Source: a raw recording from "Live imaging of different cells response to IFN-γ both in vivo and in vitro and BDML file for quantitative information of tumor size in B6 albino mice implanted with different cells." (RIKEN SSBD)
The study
Mouse tumour cell lines carry a two-promoter interferon sensing probe and are imaged in culture and, by bioluminescence, as subcutaneous tumours in mice.

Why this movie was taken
It is one of several fields from the untreated arm of a proliferation assay; no IFN-gamma was added. MC-38 mouse colon adenocarcinoma cells stably carry ISP-GAS. Left: DIC. Right, same field: cyan is nuclear Turquoise-GL from the constitutive PGK promoter (reference); red is mCherry-Akaluc driven by GAS repeats (interferon-gamma-activated sequence); overlap looks whitish. Widefield, 40x, one plane, 327 µm wide, 0.64 µm per pixel. 11 frames, nominally 2 h apart, from 0 to 20.6 h (first interval 2.6 h); time since plating unknown. Single cells cannot always be followed between frames. DIC shading was flattened and red lightly smoothed. Red has few counts and is stretched far more than cyan, so visible red does not by itself mean interferon stimulation. There is no registration, background or bleaching correction, and brightness is not comparable between movies.

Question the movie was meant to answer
Without added IFN-gamma, how do cell number, shape and the two reporter signals behave over about 20 h?

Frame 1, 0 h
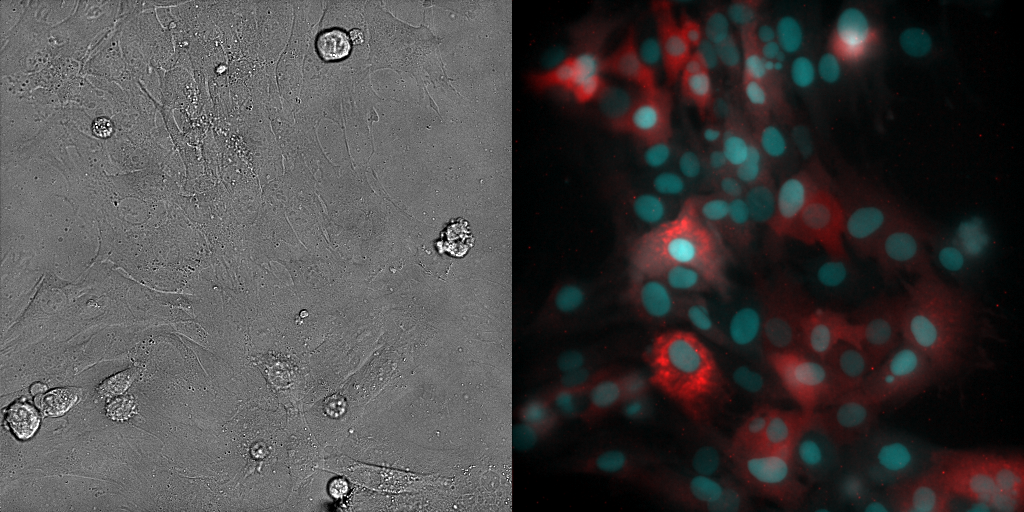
These are MC-38 mouse colon adenocarcinoma cells growing as an adherent sheet, each carrying a two-part sensor. The PGK promoter constantly makes nuclear Turquoise-GL, marking each cell and giving a reference for expression. In the usual pathway, IFN-gamma from T or NK cells binds its receptor, JAK1 and JAK2 phosphorylate STAT1, and STAT1 dimers bind GAS repeats, here driving mCherry-Akaluc. With no lymphocytes and no added cytokine, this arm tests the baseline: growth, shape and reporter leak.

Most cells are flat and well spread, with smooth oval nuclei; they are crowded and overlapping in the upper centre, sparser elsewhere. A few are rounded and refractile, which could mean mitosis, loosened attachment or death. The one near the right edge, with a knobbly surface and clumped Turquoise, is probably dying. Small Turquoise bodies among the crowded nuclei may be micronuclei or nuclear fragments.

mCherry already differs sharply between neighbours: a few cells have strong cytoplasmic signal, granular around the nucleus, while many show almost none. Turquoise varies too, so differences in transgene insertion or copy number probably contribute. Minimal-promoter leak or other STAT activity are alternatives, and the stretched mCherry display makes even low expression visible, so this is not evidence of interferon signalling.

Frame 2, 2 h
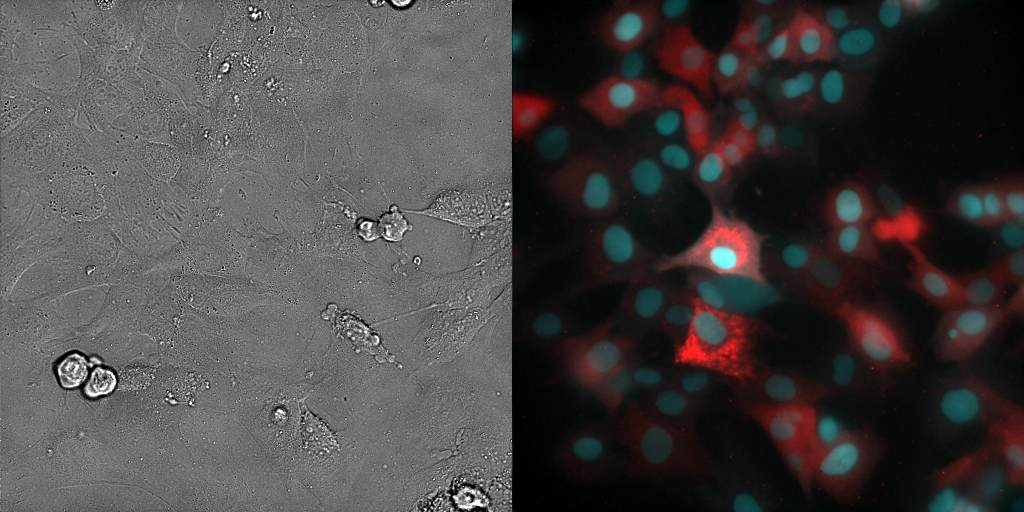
The sheet is remodelling and probably cycling, with no general rise in GAS reporter. Beside a tilted oval nucleus near the centre, a cell with a sharply nuclear Turquoise signal at 0 h now appears to have it diluted through a spindle-shaped body. Nuclear envelope breakdown at mitotic entry would release the protein this way, but the cell has not clearly rounded, so nuclear rupture or leakage remains possible. To its right, two nuclei are closely apposed, but they are probably neighbours rather than daughters: the larger holds about twice the Turquoise of the smaller and matches, in size and in its place beside an mCherry-rich cell, an oval nucleus already there at 0 h (about 260 to 280 µm²).

Next to them, a two-lobed, mCherry-rich cell with little nuclear Turquoise has contracted into knobbly, refractile lobes; death or late mitosis could explain this. The two strongest mCherry cells are probably the same ones as before, now angular with concave edges, suggesting tension between adhesions. Their persistent brightness beside dim neighbours favours stable differences in expression over a new shared stimulus.

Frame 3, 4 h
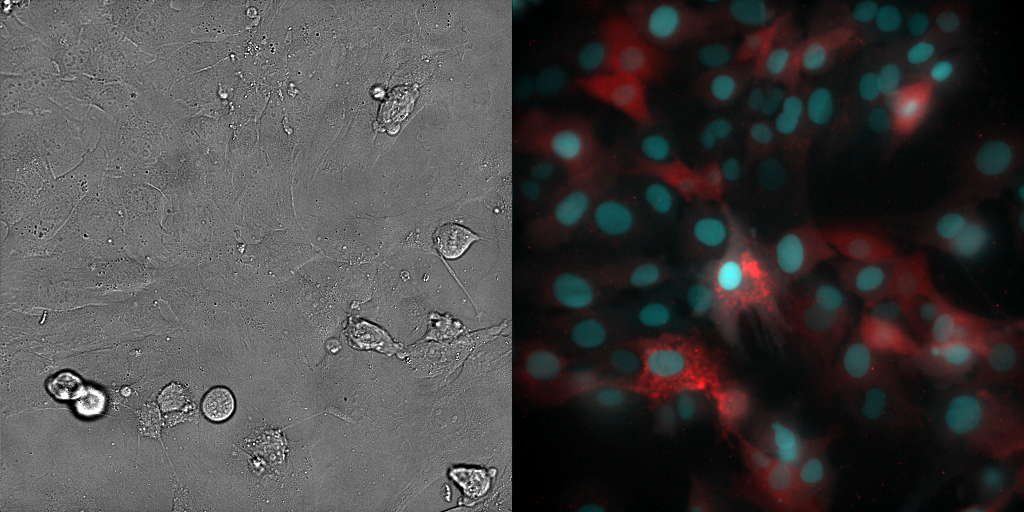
The sheet is still dividing and rearranging, without a shared rise in GAS reporter. Where the two-lobed, mCherry-rich cell sat, two flattened neighbours now carry similar mCherry and weak nuclear Turquoise. They are probably its respread daughters, so I now favour late mitosis over death for that cell. A smooth sphere has appeared in the lower field with a faint, diffuse glow; its shape suggests mitotic rounding. By contrast, the refractile pair to its left persists with almost no Turquoise, fitting dead or loosely attached cells better than mitosis.

The brightest central cell has lost its angular outline and spread into a broad fan, with mCherry puncta gathered largely on one side of its nucleus. These are probably lysosomes or other vesicles near the centrosome; mCherry is known to survive lysosomal degradation. That makes this a redistribution rather than evidence of new GAS transcription. The Turquoise-filled spindle cell is no longer recognisable, so its fate remains open.

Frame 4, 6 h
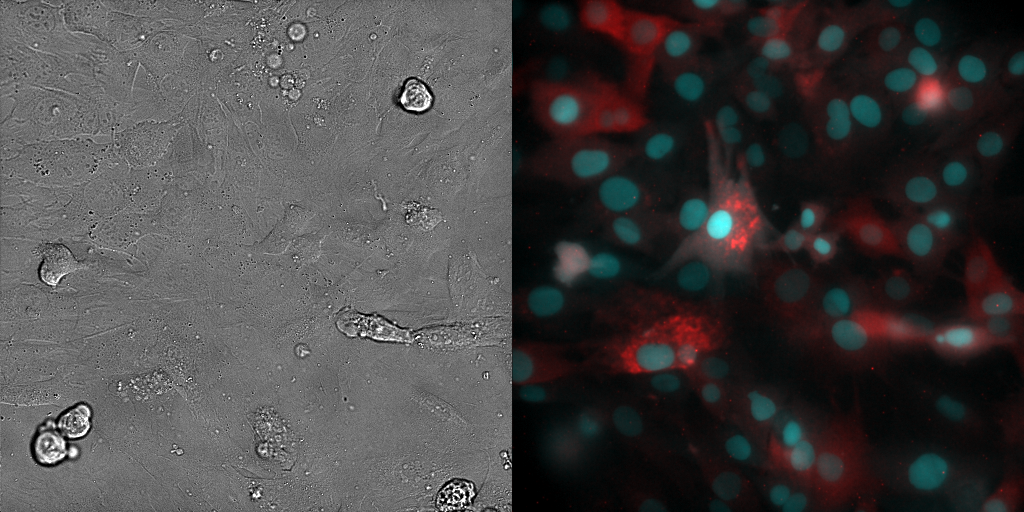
The culture keeps dividing, and the clearest example is probably abnormal. Just right of the bright mCherry cell, one large Turquoise nucleus (about 300 µm²) with mCherry-poor cytoplasm has been replaced by three bodies: two small, compact nuclei of nearly 80 µm² and a larger, dimmer third beside them. Together they hold roughly four-fifths of the Turquoise of the single nucleus, so they are probably all its products, in early G1 before nuclear expansion and full spreading. A tripolar mitosis would give three; a normal division beside an unrelated dim nucleus is the alternative. The smooth sphere has gone, consistent with mitotic exit, but I cannot assign its daughters confidently.

Two other cells are losing adhesion: the upper-right mCherry cell has contracted from an irregular body into a refractile one, and a cell at the left has drawn into a lobed, tailed shape. Both have diffuse Turquoise, so mitosis or loss of nuclear integrity in dying cells remains possible.

The two brightest mCherry cells remain bright while their perinuclear vesicles redistribute. Most neighbours remain dim, so a stable cell-to-cell difference still fits better than a shared GAS response.

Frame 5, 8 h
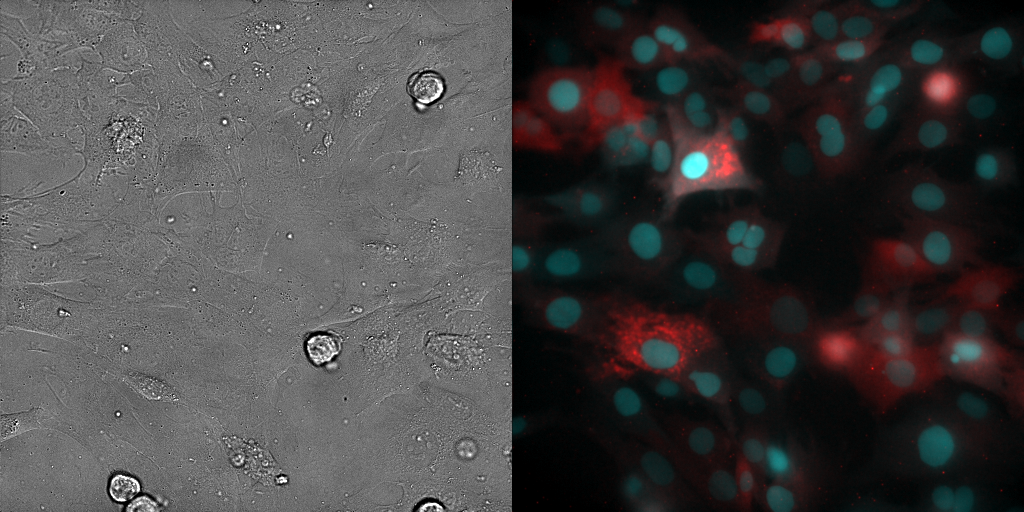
The culture is migrating and dividing, and the abnormal division has left one probable multinucleate cell. Beside the bright mCherry cell, three similar Turquoise nuclei are packed together inside what looks like one flat, faintly mCherry-positive cell. They probably correspond to the three nuclei seen there at 6 h; each has enlarged to about 150 µm² and the compact two have dimmed, as nuclei do when they expand after mitosis. Their combined Turquoise is close to that of the single nucleus present at 4 h, so tripolar mitosis with failed cytokinesis is plausible, though closely touching cells or refusion of separated daughters would look similar.

The bright mCherry cell has moved about 40 µm toward its former long processes, which have shortened, and its rear edge is now a concave arc. Most nearby nuclei have moved far less, so this fits traction-driven migration. To its left, a granular body holds several small Turquoise lobes, from a fragmented nucleus or a micronucleated cell.

At the lower right, the elongated mCherry cell has probably retracted into a refractile sphere, by mitotic rounding or death. The upper-right cell is still round after 2 h, making ordinary mitosis less likely than detachment, death or mitotic arrest. mCherry remains patchy, without a shared GAS response.

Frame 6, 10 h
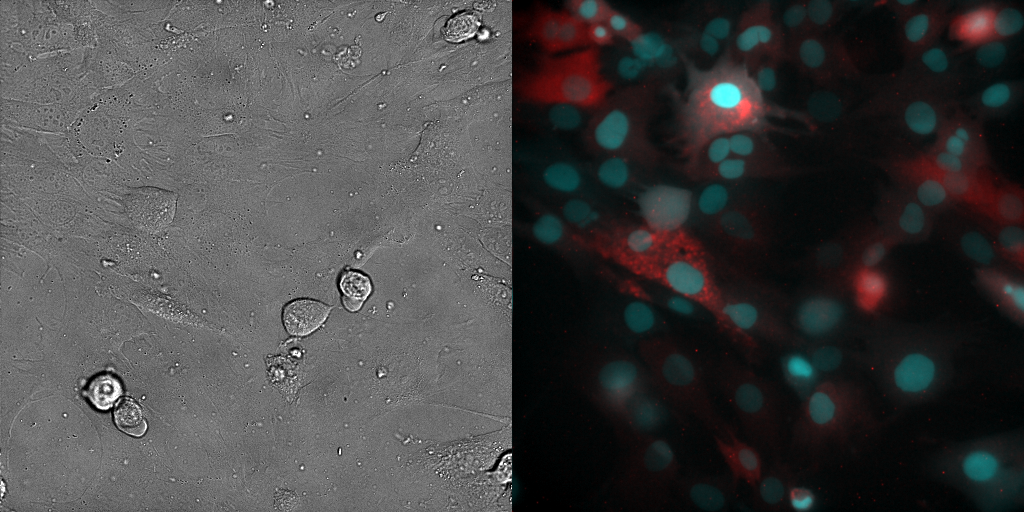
Two cells are probably entering mitosis, so proliferation continues without added IFN-gamma. Below the trinucleate cell, one has drawn into a compact body with retraction fibres; to its lower right, another has become a smooth, refractile teardrop. Turquoise fills both instead of outlining a nucleus, as expected when the nuclear envelope breaks down, although nuclear rupture would also disperse it.

The three clustered nuclei stay together as their neighbours rearrange, strengthening the case for one multinucleate cell. The rounded mCherry cell nearby has become lobed after at least 2 h, and the upper-right one remains contracted after 4 h; both now fit death or failed mitosis better than normal division. At the lower edge, a small body has Turquoise packed into a bright crescent beside an mCherry-rimmed space, probably the condensed nucleus of a dying cell, so loss accompanies division.

The brightest mCherry cell has rounded its outline and gathered its vesicles into a compact cluster beside an intact nucleus, so it is reshaping, not dividing. mCherry stays confined to scattered cells.

Most cells have been displaced together by about 45 µm, which reflects movement of the field, so individual migration cannot be judged over this interval.

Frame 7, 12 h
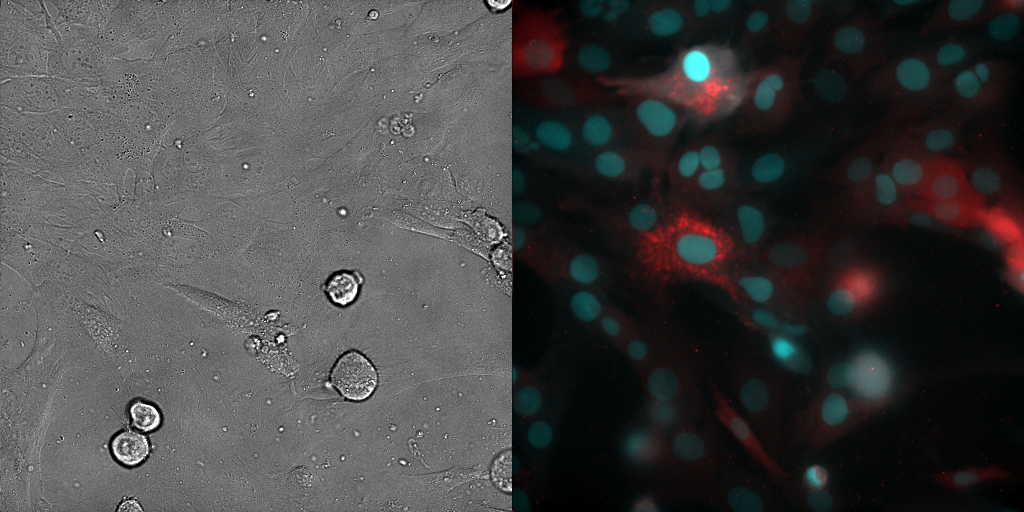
The population keeps cycling without added IFN-gamma, and probably another cell has entered mitosis. A large, smooth sphere with Turquoise throughout now lies near where a big, sharply outlined nucleus sat at 10 h. That nucleus has no clear counterpart and held a similar amount of Turquoise, so probably a late-cycle cell has rounded and lost its nuclear envelope. The earlier teardrop is a poorer match, since it held less than half as much. The fibre-anchored cell has disappeared as a compact body, consistent with mitotic exit, but I cannot identify two daughters.

The three clustered nuclei keep their arrangement while their neighbours shift, further supporting a shared cytoplasm. The refractile mCherry cell remains round after at least 4 h, favouring death or arrest.

Both vesicle-rich mCherry cells are reshaping around intact nuclei: one extends a long process, while the other gathers its puncta into a perinuclear halo. Intense mCherry at the right edge coincides with thick, contracted cells, so thickness or cells moving into view could explain it without GAS induction.

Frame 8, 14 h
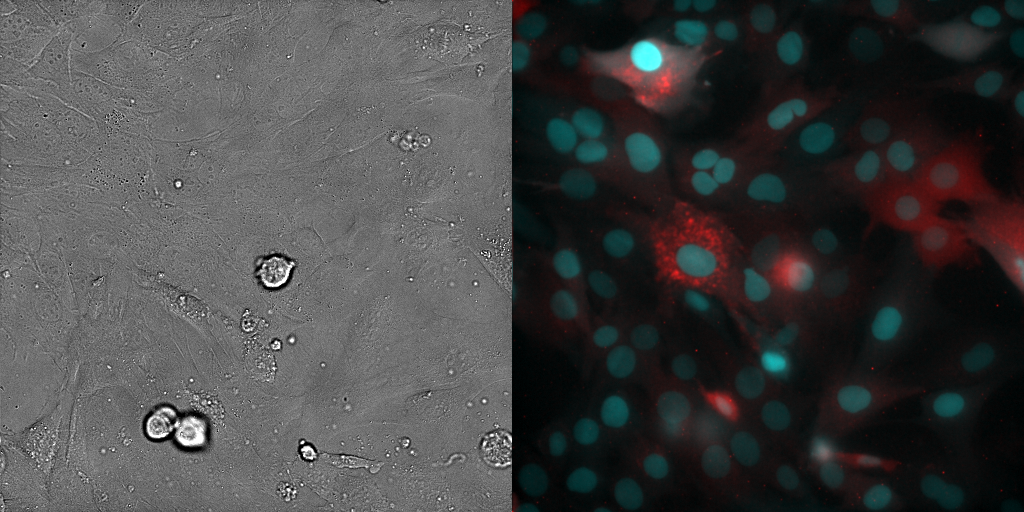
The cells are still cycling and respreading without a shared GAS response. The large Turquoise-filled sphere is gone, and two flat, mCherry-poor cells with intact nuclei, about 65 µm apart, now flank its former position. Together they hold about as much Turquoise as the sphere, so they are probably its daughters; the mCherry-bearing cell between them was already there at 12 h. At the upper right, a flat spindle cell has Turquoise throughout and no nuclear outline, from early mitosis or nuclear leakage.

The brightest mCherry cell's nucleus is about 1.7 times its 0 h area, and its Turquoise has at least doubled, far more than in the other vesicle-rich cell, as expected of a cell growing toward division, though continued accumulation alone would look similar.

At the right edge, the thick, contracted mCherry cells have flattened, and the signal now spreads more thinly around several nuclei. This favours thickness over GAS induction as the cause of the earlier intensity.

The three clustered nuclei have rotated together, as expected in one shared cytoplasm. Above them, another nucleus is deeply indented with its lobes still joined.

The refractile mCherry cell remains round after at least 6 h. Its blurred signal has changed sides relative to a sharp nucleus, which probably belongs to a flat cell beneath, so it is likely loose, dying or arrested. In the central cell, the mCherry vesicles have dispersed again around an intact nucleus.

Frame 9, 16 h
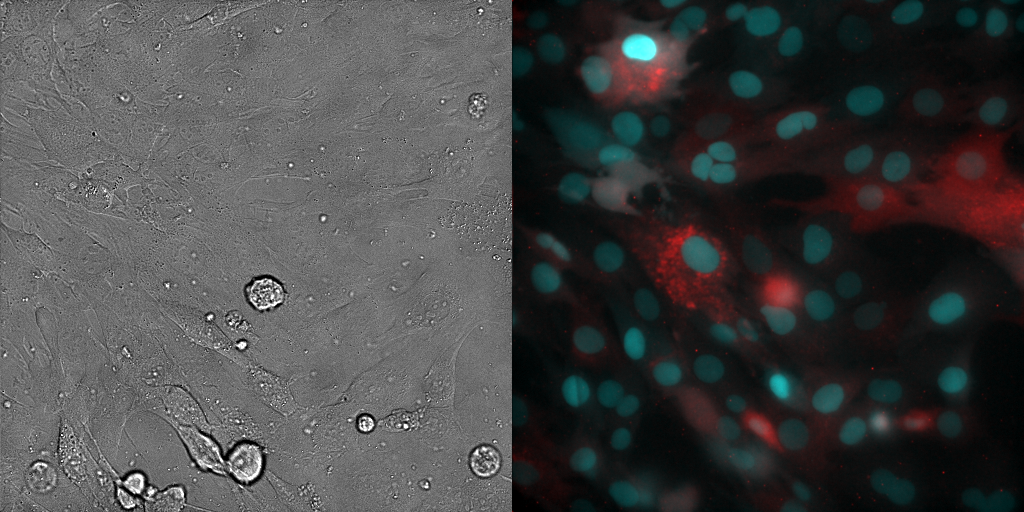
The cells are still respreading and changing adhesion, with no shared GAS response. The mCherry-rich cells at the right edge have flattened into a broad, stretched band with a smooth concave margin, as expected for cells under tension between adhesions. This continues to favour changing thickness over induction.

In the lower field, the refractile pair has probably shifted together: one partner is still round, while the other is lens-shaped and tethered to it. A refractile pair has been there since early in the movie, so a loosely attached cell regaining some grip fits better than a fresh division. Near the upper left, one cell has Turquoise through an angular body, and beside it is a ragged-edged cell with both reporters in its cytoplasm; only sharply outlined nuclei were there at 14 h. Nuclear leakage or stress is possible. Neither cell has rounded, which argues against full mitotic rounding but not against early or late mitosis in flat cells.

The refractile mCherry cell, round for at least 8 h, has slid off the sharp nucleus, confirming that this nucleus belongs to another cell. The three clustered nuclei and the indented nucleus persist, so these abnormalities are stable.

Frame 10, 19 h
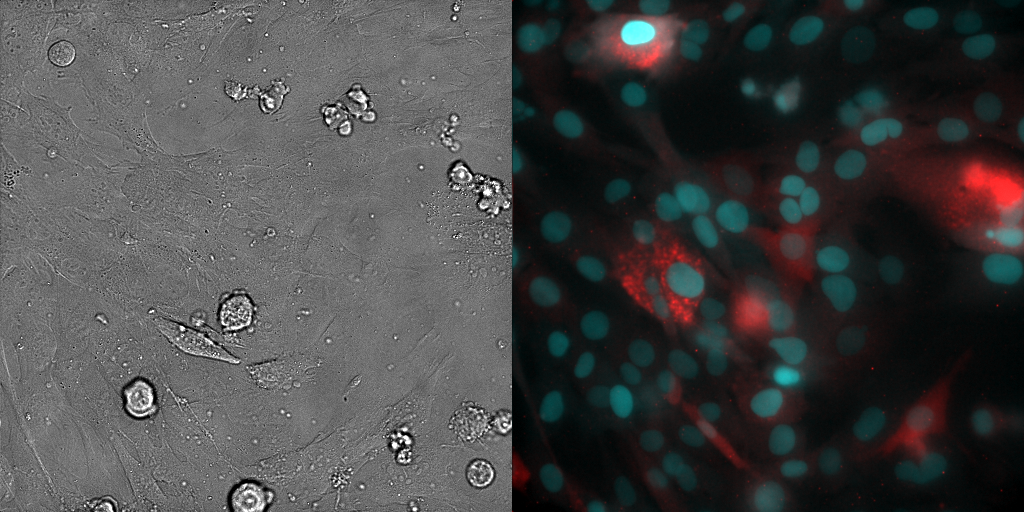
Cell loss is now conspicuous alongside growth: several knobbly, blebbing bodies have appeared across the upper field, where a gap has opened in the sheet. One cluster contains fragmented, out-of-focus Turquoise with faint mCherry, as expected of a cell that has broken up, probably by apoptosis. Its parent cannot be named: it lies at least 90 µm from the ragged, double-reporter cell of 16 h, relative to any well-tracked neighbour. That ragged cell and its angular neighbour are no longer recognisable, and several closely apposed, intact nuclei now lie near where they were, so recovery or division is as possible as death.

The stretched mCherry band has broken up. A cell with a dim nucleus has probably recoiled toward the trinucleate cell, while mCherry near the right edge has concentrated beside thick, refractile bodies. Failed adhesion under tension would explain both, so this brightening again does not require GAS induction. At the lower right, a compact mCherry cell has probably respread into a triangular body with a long process.

The refractile mCherry cell remains round with a knobbly margin after at least 10 h, favouring death over arrest. The three clustered nuclei, the indented nucleus and the vesicle-rich cell persist, with no shared mCherry rise.

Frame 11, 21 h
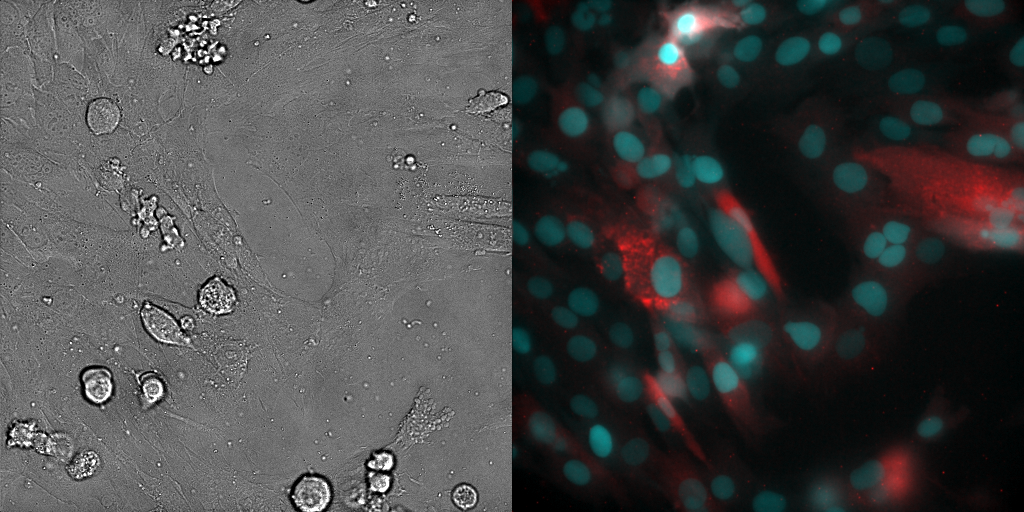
The brightest mCherry cell, recognisable since 0 h, has now probably divided: at the upper edge, two compact, very bright nuclei, each with mCherry-rich cytoplasm, replace its single enlarged one. Their combined Turquoise is at least that of the parent nucleus, so high expression of both reporters passed to both. A heap of blebbing debris lies against them, but their rounded nuclei and spread cytoplasm fit daughters better than fragments. Nearby, a smooth sphere about 22 µm wide with diffuse Turquoise probably marks another mitosis.

The sheet is opening at the same time. Central cells and the trinucleate cell have moved apart, widening a gap with almost no reporter signal. The mCherry cell with a dim nucleus has probably lost its hold beside the trinucleate cell and recoiled to the opposite margin as a tight spindle; thickening alone could explain its brighter mCherry. Its neighbour has Turquoise through a large spindle body without a distinct nucleus, so leakage under strain or early mitosis is possible.

The triangular lower-right cell has probably contracted again. The trinucleate cell moved as one unit, and the refractile mCherry cell remains round after at least 12 h. Over about 20 h, division accompanies loss and detachment, while mCherry stays cell-specific, supporting baseline expression over interferon signalling.

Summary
These MC-38 cells make nuclear Turquoise constantly from the PGK promoter, while GAS repeats drive mCherry-Akaluc. IFN-gamma is known to activate GAS through JAK1/JAK2 and phosphorylated STAT1, but none was added here, so the movie shows resting behaviour. At 0 h most cells were flat and spread, and mCherry already differed sharply between neighbours. Probable divisions followed: an mCherry-rich cell into two by 4 h, one mCherry-poor nucleus into three by 6 h, a cell that rounded at 12 h and respread as two at 14 h, and the brightest cell of the field, whose nucleus enlarged from about 180 to 300 µm² by 14 h and was two by 21 h. The probable trinucleate cell lasted to the end. A refractile mCherry cell stayed round from 8 h, which fits death or arrest better than normal mitosis. From 16 to 21 h, adhesion under tension may have failed: the stretched mCherry-rich cells recoiled, a gap widened, and blebbing bodies appeared by 19 h. Bright mCherry patches changed mainly as cells contracted, spread or moved their vesicles, never as a shared rise.

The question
The movie answers this partly. Nuclei in view went from about 87 at 0 h to 68 at 10 h and 99 at 21 h, but the field moved, so this is not a growth rate. Two sister untreated fields rose from about 64 to 157 and 121 to 186, so proliferation without IFN-gamma is well supported. Spread cells coexist with rounding, retracting and blebbing ones, and loss is more evident by 19 to 21 h. Turquoise stays mostly nuclear and varies between cells, becoming diffuse in probable mitotic, leaky or dying cells. Perinuclear mCherry relative to nuclear Turquoise fell by about a quarter by 14 h and stayed there; in the sister fields this ratio was flat in one and rose by about a third in the other. Only trends within a field can be read, since display scaling differs and background and bleaching are uncorrected. This supports cell-specific baseline expression, but without a matched stimulated field, a small induction or endogenous STAT activity cannot be excluded.

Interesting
1. Three nuclei stay together from 8 to 21 h while their neighbours rearrange. They probably came from one nucleus present at 4 h, because three appeared in its place by 6 h with similar total Turquoise. Tripolar mitosis with failed cytokinesis is the best reading, refusion of daughters less so. Groups of closely packed nuclei also occur in both sister fields. Faster imaging with membrane and centrosome markers would test the origin.

2. The two reporters scale only loosely (correlation about 0.4 to 0.6 across cells): the brightest cell is high in both, while the other vesicle-rich cell pairs strong mCherry with ordinary Turquoise. The brightest cell's two daughters are again high in both, which suggests a heritable difference. Integration site, copy number or STAT activity could contribute; confidence is moderate. Clonal lines, insertion mapping and JAK inhibition or STAT1 loss would separate these.

3. mCherry puncta gather and disperse around intact nuclei (6, 10 and 16 h). Red fluorescent proteins resist lysosomal proteolysis and can accumulate there [PMC9385206]. If these puncta are lysosomes, the signal would record past expression and lag behind promoter activity. Movement is well supported, identity is a guess. LAMP1 co-imaging and a translation-block chase would test it.

